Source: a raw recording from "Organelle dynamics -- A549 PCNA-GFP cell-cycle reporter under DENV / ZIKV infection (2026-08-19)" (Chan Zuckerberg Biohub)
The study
A549 human lung adenocarcinoma cells, endogenously tagged with PCNA-GFP, were left uninfected or infected with Dengue or Zika virus (MOI 5; 70,000 cells seeded per well) and filmed live in 3D on the mantis label-free and light-sheet microscope. Each condition has one well with 25 fields; fields of one well may overlap, so they are not independent replicates.

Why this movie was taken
It is one uninfected control field, for comparison with the infected wells; nobody chose it for what it shows. Left panel: PCNA-GFP in white, a reporter of DNA replication foci in S phase. Right panel: label-free phase of the same field, a single plane. No channel reports infection. There are 67 frames, 30 min apart, from 5 h to 38 h after the other wells were infected; 0.227 µm per pixel. Fluorescence is a projection that may not span the full cell depth, reduced in size and shown at fixed contrast with gamma 0.55; the brightest parts can saturate. Bleaching, drift and focus are uncorrected. Virtual-stain channels are not shown.

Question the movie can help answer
How do the PCNA signal and the appearance of cells and nuclei behave over time without virus?

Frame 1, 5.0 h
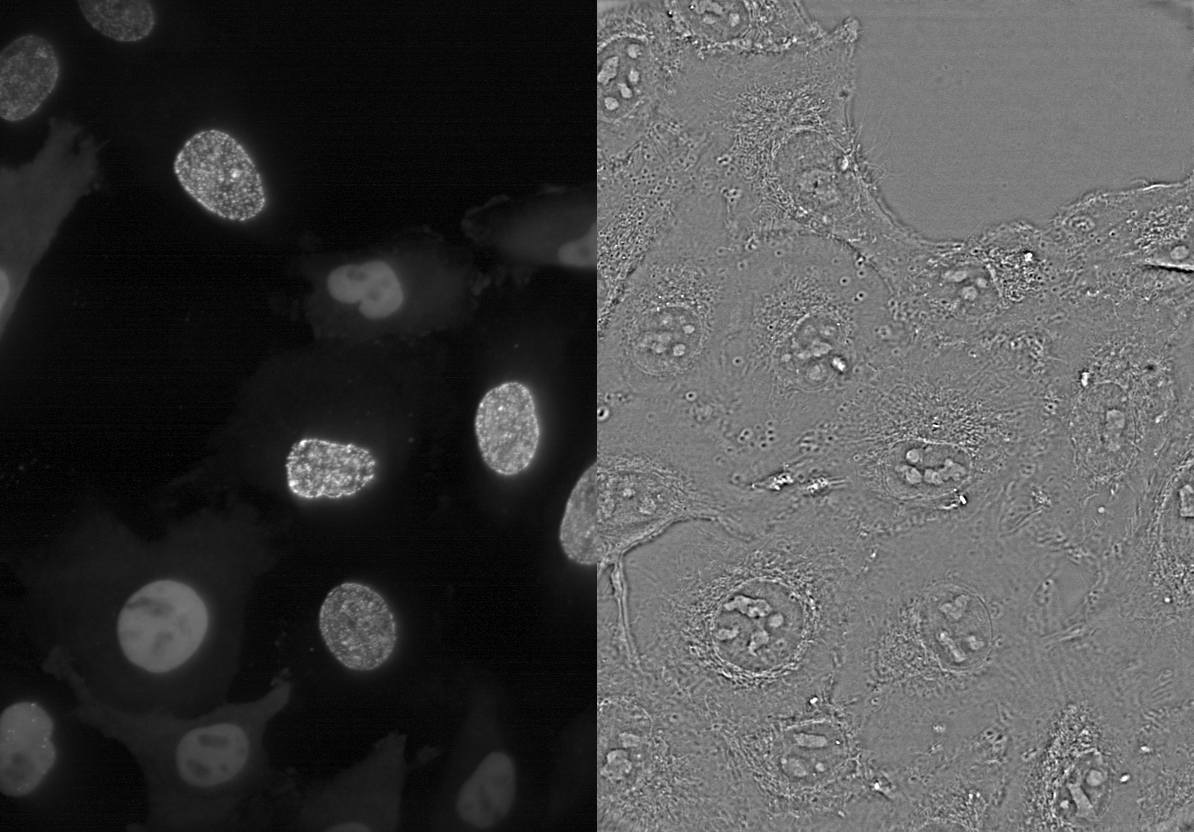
These A549 cells form an unsynchronised, spread epithelial sheet, and PCNA-GFP reports where each labelled cell is in its cycle. PCNA is a sliding clamp that tethers polymerases to DNA. Outside S phase it is largely free in the nucleoplasm, but during replication it is loaded at forks and gathers into foci, whose pattern changes as euchromatin and then heterochromatin is copied. This uninfected field asks how cycling, division and cell appearance proceed without dengue or Zika virus.

Around half of the labelled cells are replicating now. Several nuclei carry many fine foci. In some of them foci also line the nuclear rim, which in HeLa cells is copied after the interior (PMC3447815), so those are probably past early S. The irregular nucleus near the centre has coarser clusters along its rim and interior, probably mid to late S. At the lower-left edge one nucleus keeps only a few bright puncta in diffuse PCNA, probably near the S/G2 boundary. Other nuclei hold smooth PCNA excluded from the nucleoli, with faint cytoplasmic signal, so they are in G1, G2 or arrest; the large round one may be G2, but one frame cannot settle that.

Phase shows flat, attached cells with prominent nucleoli and granular perinuclear cytoplasm, bordering open substrate. No cell is clearly in mitosis. A few nuclei visible in phase have no detectable PCNA-GFP, perhaps because those cells are untagged or express very little, so dark nuclei cannot be staged.

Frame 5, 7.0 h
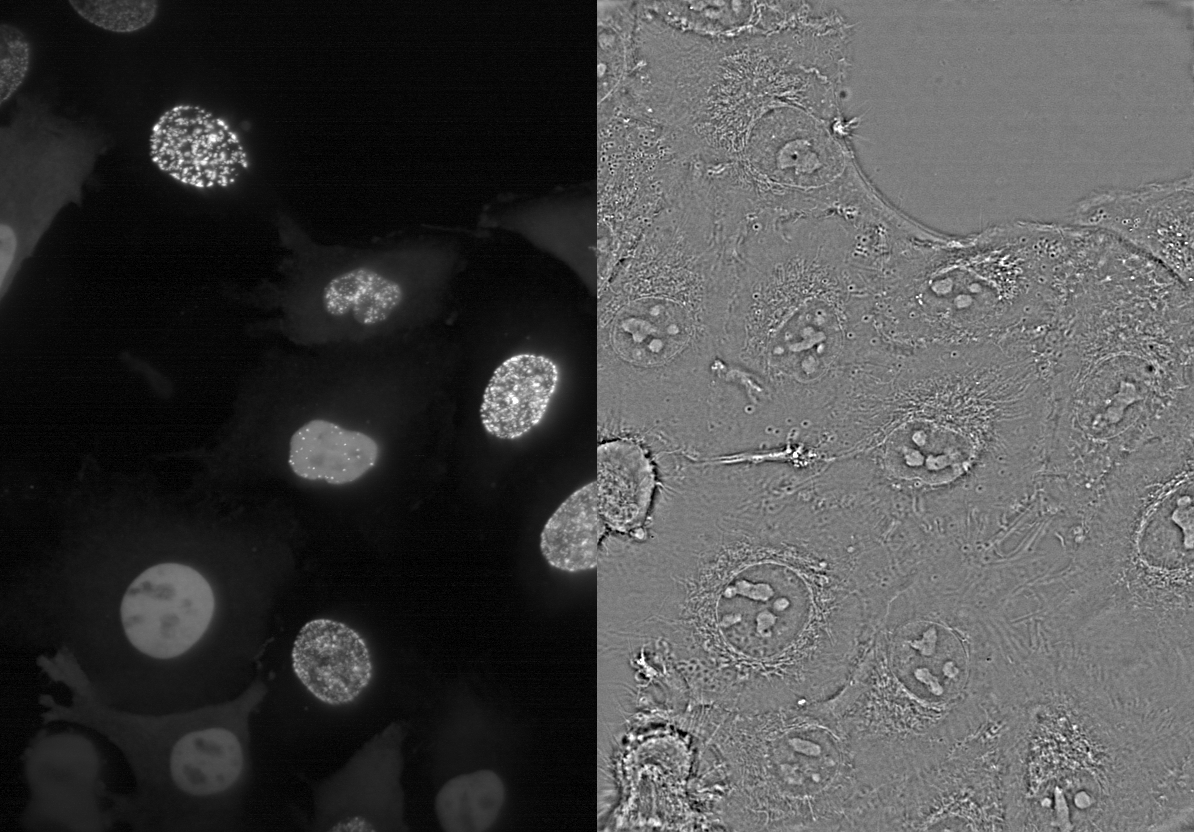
The cells move through the cycle independently, and several cross phase boundaries in these two hours. The irregular central nucleus finishes replication: its foci became fewer and coarser until 6.5 h, then within half an hour PCNA returned to the nucleoplasm, leaving only scattered puncta. This supports the late-S reading; clamps are probably unloaded as the last heterochromatic forks terminate, putting the cell at the S/G2 boundary.

The lobed nucleus above it does the opposite. Its PCNA stayed diffuse to 6.0 h, then gathered into foci by 6.5 h and stronger ones by 7.0 h, so it was probably in G1 and has fired origins. The nucleus near the open substrate and the one to the right of centre sharpen their foci as S phase advances.

The lower-left cell enters mitosis. Its nucleus loses its few remaining puncta by about 6.0 h, and at 6.5 h PCNA spills into the cytoplasm around a fading nuclear outline, consistent with nuclear envelope breakdown. By 7.0 h the cell has rounded and a PCNA-poor band crosses it, probably condensed chromosomes excluding the free protein. An unlabelled neighbour also rounds, perhaps for division, though its chromosomes are not resolved. The large round nucleus remains diffuse and unstaged.

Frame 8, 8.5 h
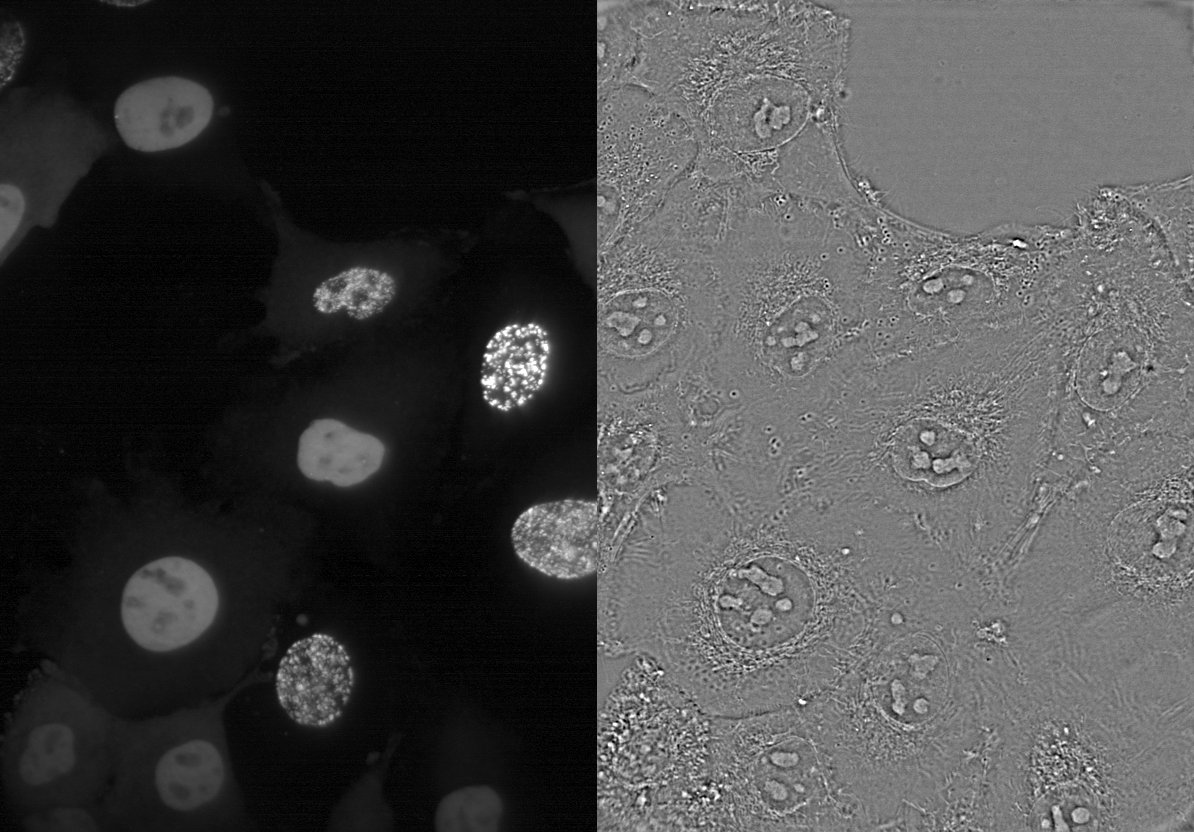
A second cell now leaves S phase, repeating the sequence seen in the central nucleus. In the nucleus beside the open substrate, foci coarsen through 7.5 h against a dark nucleoplasm. By 8.0 h PCNA is diffuse with only a few peripheral puncta, and by 8.5 h almost none remain. The brightening nucleoplasm suggests that clamps are released into the free pool rather than destroyed. The central nucleus loses most of its puncta over the same period but still holds a few faint ones at 8.5 h, so a few late forks or post-replicative repair sites probably outlast bulk synthesis by more than an hour. Both cells are probably now in G2.

The nucleus right of centre takes on coarser, brighter clusters, consistent with mid to late S, while the lobed nucleus keeps finer foci.

The lower-left cell completes mitosis. By 7.5 h it has become two blebbing bodies meeting at a narrow neck, as expected in late cytokinesis, and one already shows a dim re-formed nucleus. By 8.0 h the second daughter's nucleus is also visible at the field edge, and the first gains nuclear contrast as PCNA is re-imported in early G1. Its unlabelled neighbour also flattens, with its division unconfirmed.

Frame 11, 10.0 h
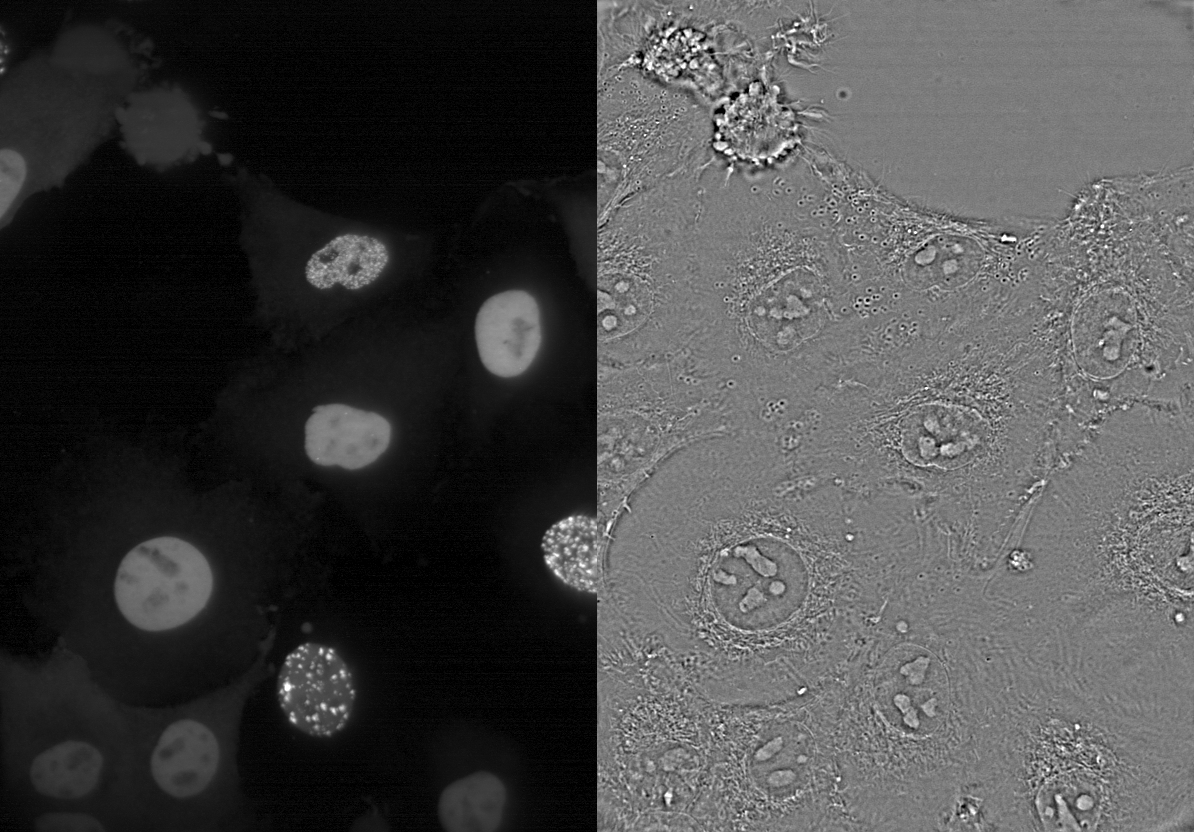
The cell beside the open substrate goes from the end of S phase to division within about two hours. Its foci had largely dispersed by 8.0 h and its nucleus is still intact at 9.0 h. By 9.5 h it has rounded up on retraction fibres and PCNA fills the cell, as expected once the nuclear envelope breaks down. By 10.0 h there are two blebbing bodies, each with diffuse PCNA, probably daughters in late cytokinesis whose contracting cortex drives the blebs. This supports the G2 call and implies a G2 of only about 1 to 1.5 h, if bulk replication really ended by 8.0 h.

The nucleus right of centre leaves S phase abruptly: clusters thin against a brightening nucleoplasm at 9.0 h and are gone by 9.5 h. The lower nucleus follows, with sparse large foci at 10.0 h, while the lobed one keeps fine foci. The central nucleus still shows a few tiny puncta three hours after its bulk foci dispersed, so a few PCNA sites can persist well into G2.

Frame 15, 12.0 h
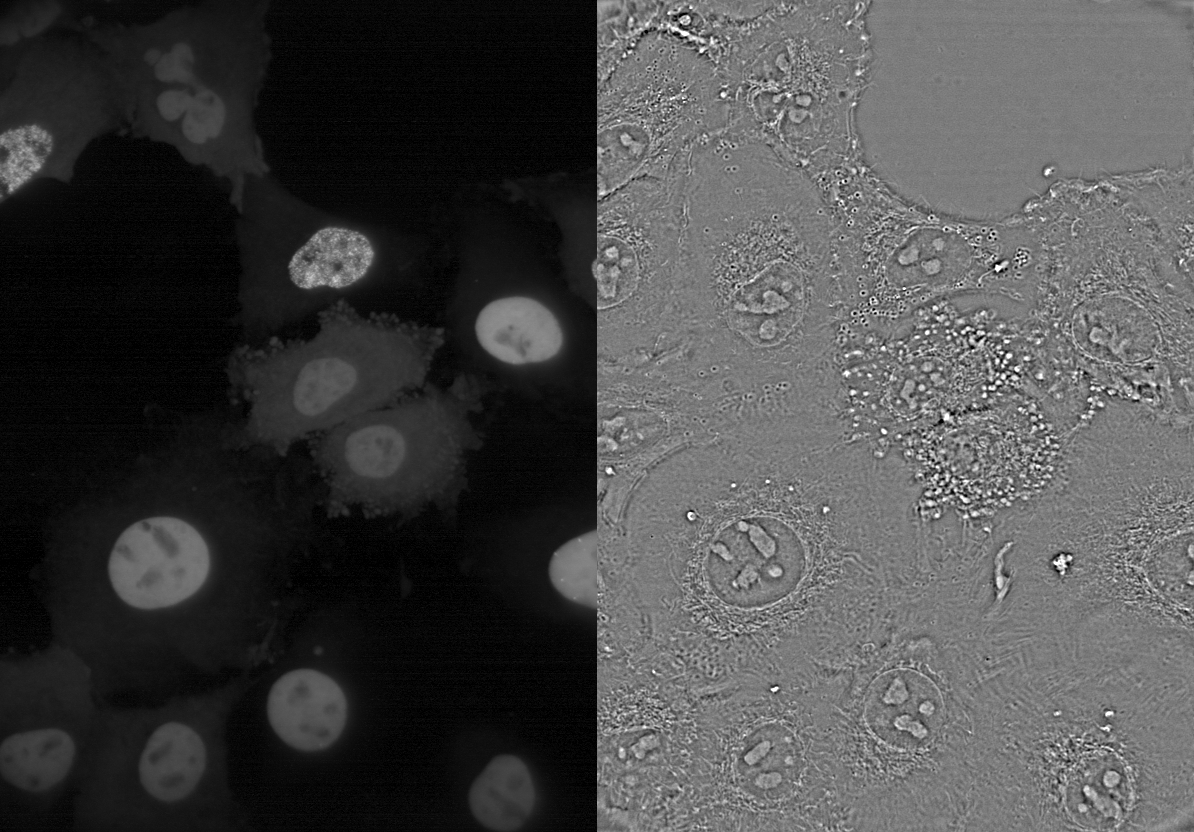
The central cell completes mitosis, confirming that its diffuse PCNA marked G2. Its nucleus is intact at 10.0 h. By 10.5 h its outline is wrinkled and PCNA fills the cytoplasm, as expected when the envelope becomes permeable around prometaphase. At 11.0 h the rounded, elongated cell has two faint PCNA-poor bands, probably separating chromosome sets in anaphase. By 11.5 h two daughters are re-spreading with blebbing margins, and their nuclei re-import PCNA. G2 lasted about 3 to 3.5 h here, longer than in the edge cell, so G2 length varies without virus.

The edge cell's daughters have also flattened, and both have misshapen nuclei. One has several separate-looking lobes plus a small micronucleus-like body, and its sister's nucleus is lobed too before it slips out of the field. Abnormality in both sisters points to a shared mitotic fault, perhaps chromosome missegregation or uneven envelope reassembly; uninfected cells can therefore show abnormal nuclei too.

The lower nucleus releases its last large foci by 10.5 h. The right-edge nucleus frees most of its clamps by 11.0 h, when isolated foci stand in bright nucleoplasm, and keeps a few puncta at 12.0 h. At the left edge, a diffuse nucleus gains strong foci by 10.5 h, entering S phase.

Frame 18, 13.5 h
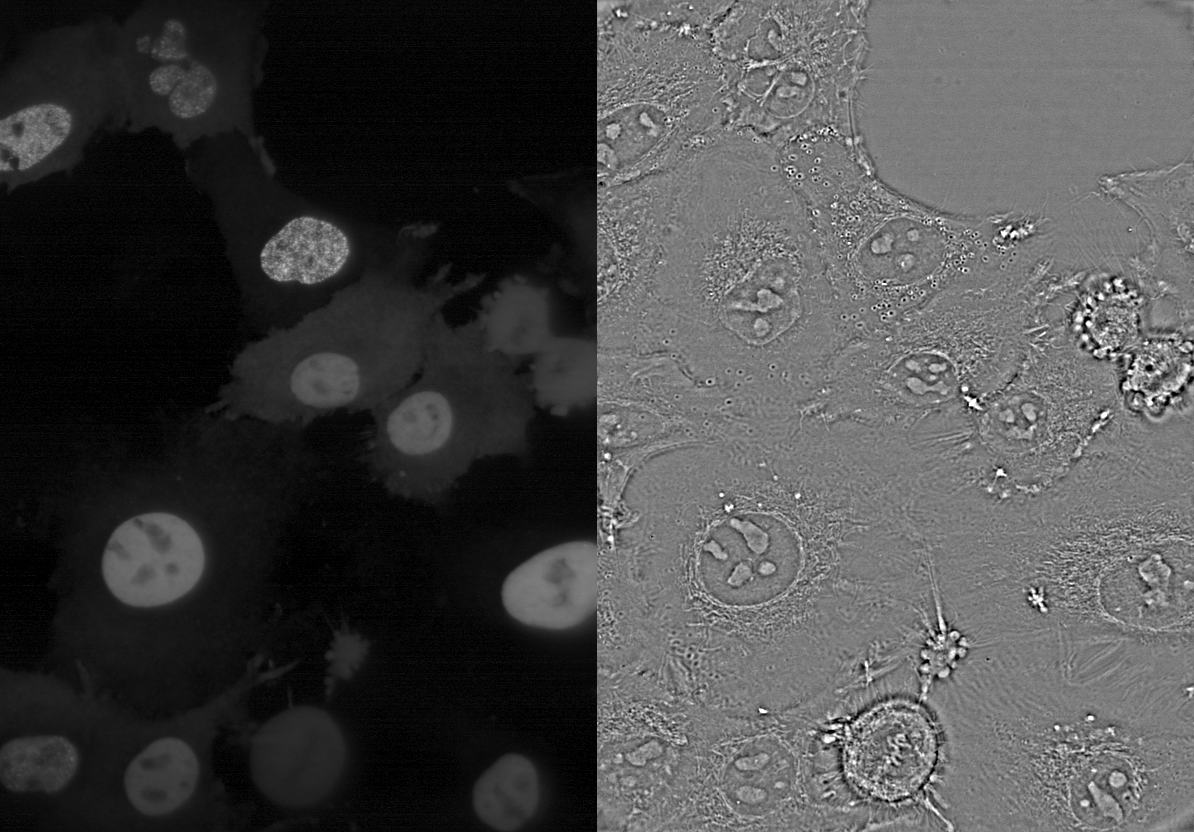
Two more cells finish G2 and enter mitosis. The cell right of centre, free of foci since 9.5 h, has an intact nucleus at 12.5 h. By 13.0 h it is narrow and PCNA fills it, as expected after envelope breakdown, and by 13.5 h it is two blebbing daughters. In the lower cell the nucleoli fade as it retracts at 13.0 h. By 13.5 h it is round, with PCNA dispersed around a thin PCNA-poor bar and condensed chromosomes in phase, consistent with metaphase. Both spent roughly 3 h in G2, making the edge cell's brief G2 the exception.

That edge cell's multilobed daughter gains foci in its separate-looking lobes by 13.5 h, starting S phase only about 3.5 h after division. The near-simultaneous onset suggests shared cytoplasmic S-phase signals, and the abnormal nucleus has not blocked replication. The lower-left nucleus, a daughter of the cell that divided at about 7 h, also becomes punctate at 13.5 h, so its G1 lasted about 6 h.

The central daughters flatten and keep concentrating PCNA in focus-free G1 nuclei, while the right-edge nucleus loses nearly all its puncta.

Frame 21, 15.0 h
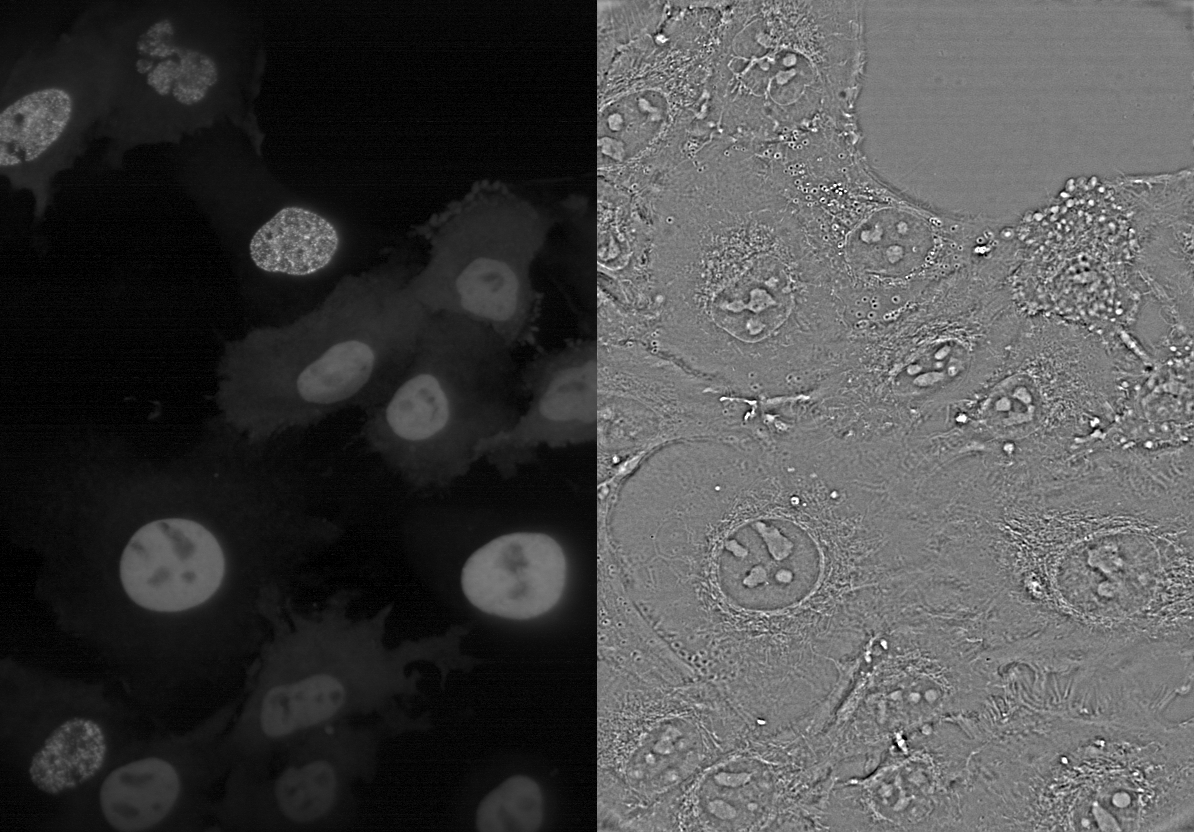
The lower cell completes division. Its rounded mitotic body becomes two blebbing daughters by 14.0 h, and by 15.0 h both have spread, with PCNA back in focus-free nuclei and nucleoli visible in phase. The pair right of centre is a little ahead: dim nuclei re-form at 14.0 h, then gain contrast over the cytoplasm and show nucleolar exclusion, as expected when import resumes and nucleoli rebuild. An unlabelled left-edge cell rounds at 14.0 h and is no longer round by 15.0 h, probably another division.

Replication continues independently. The lower-left nucleus sharpens its foci as S phase proceeds, whereas the central daughters remain focus-free 3.5 h after division, by which time the edge cell's multilobed daughter was already replicating. G1 length therefore also varies. The lobed nucleus, in S phase since 6.5 h, now carries dense, evenly spread fine foci, some along its rim, suggesting that replication has reached more of the genome, probably toward mid S.

The large round nucleus has stayed diffuse for 10 h, so it may be arrested or in a long G1 or G2.

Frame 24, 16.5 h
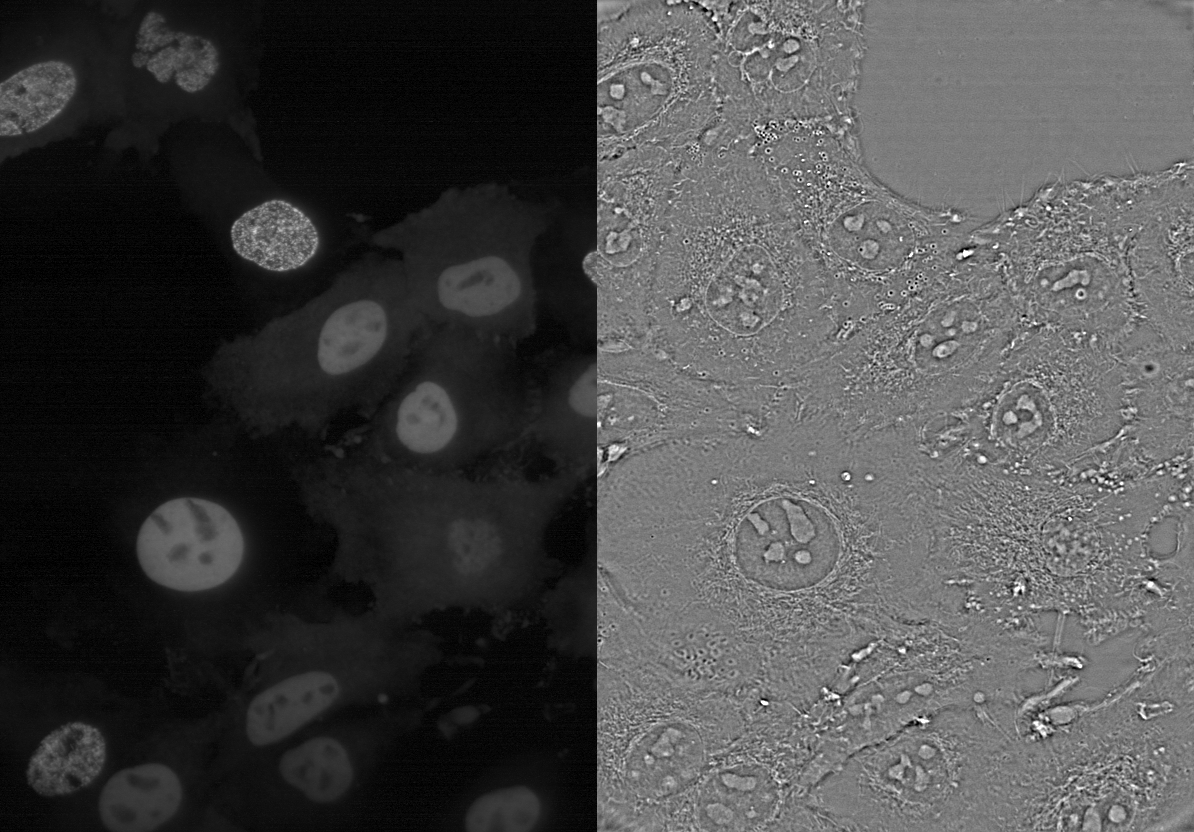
The large cell at the right edge divides, going from an intact nucleus to mitotic exit within an hour. At 15.0 h PCNA is smooth and nuclear. By 15.5 h the cell has rounded on retraction fibres, its nuclear envelope has broken down, and PCNA fills the cytoplasm around a thin PCNA-poor bar, probably an edge-on metaphase plate. By 16.0 h a flattening daughter is present, with its probable sister at the field edge. At 16.5 h the daughter's small, lobulated nucleus is only slightly brighter than the cytoplasm, so import has just resumed around decondensing chromosomes. This nucleus freed most of its clamps at about 11 h, so its G2 lasted about 4 to 4.5 h, even though a few puncta lingered for much of that time.

The older daughters stay focus-free with clear nucleolar exclusion, so the central pair's G1 now exceeds 5 h. The nucleus replicating since 6.5 h still has dense foci after 10 h, while the multilobed nucleus keeps replicating. The large round nucleus remains diffuse and does not divide.

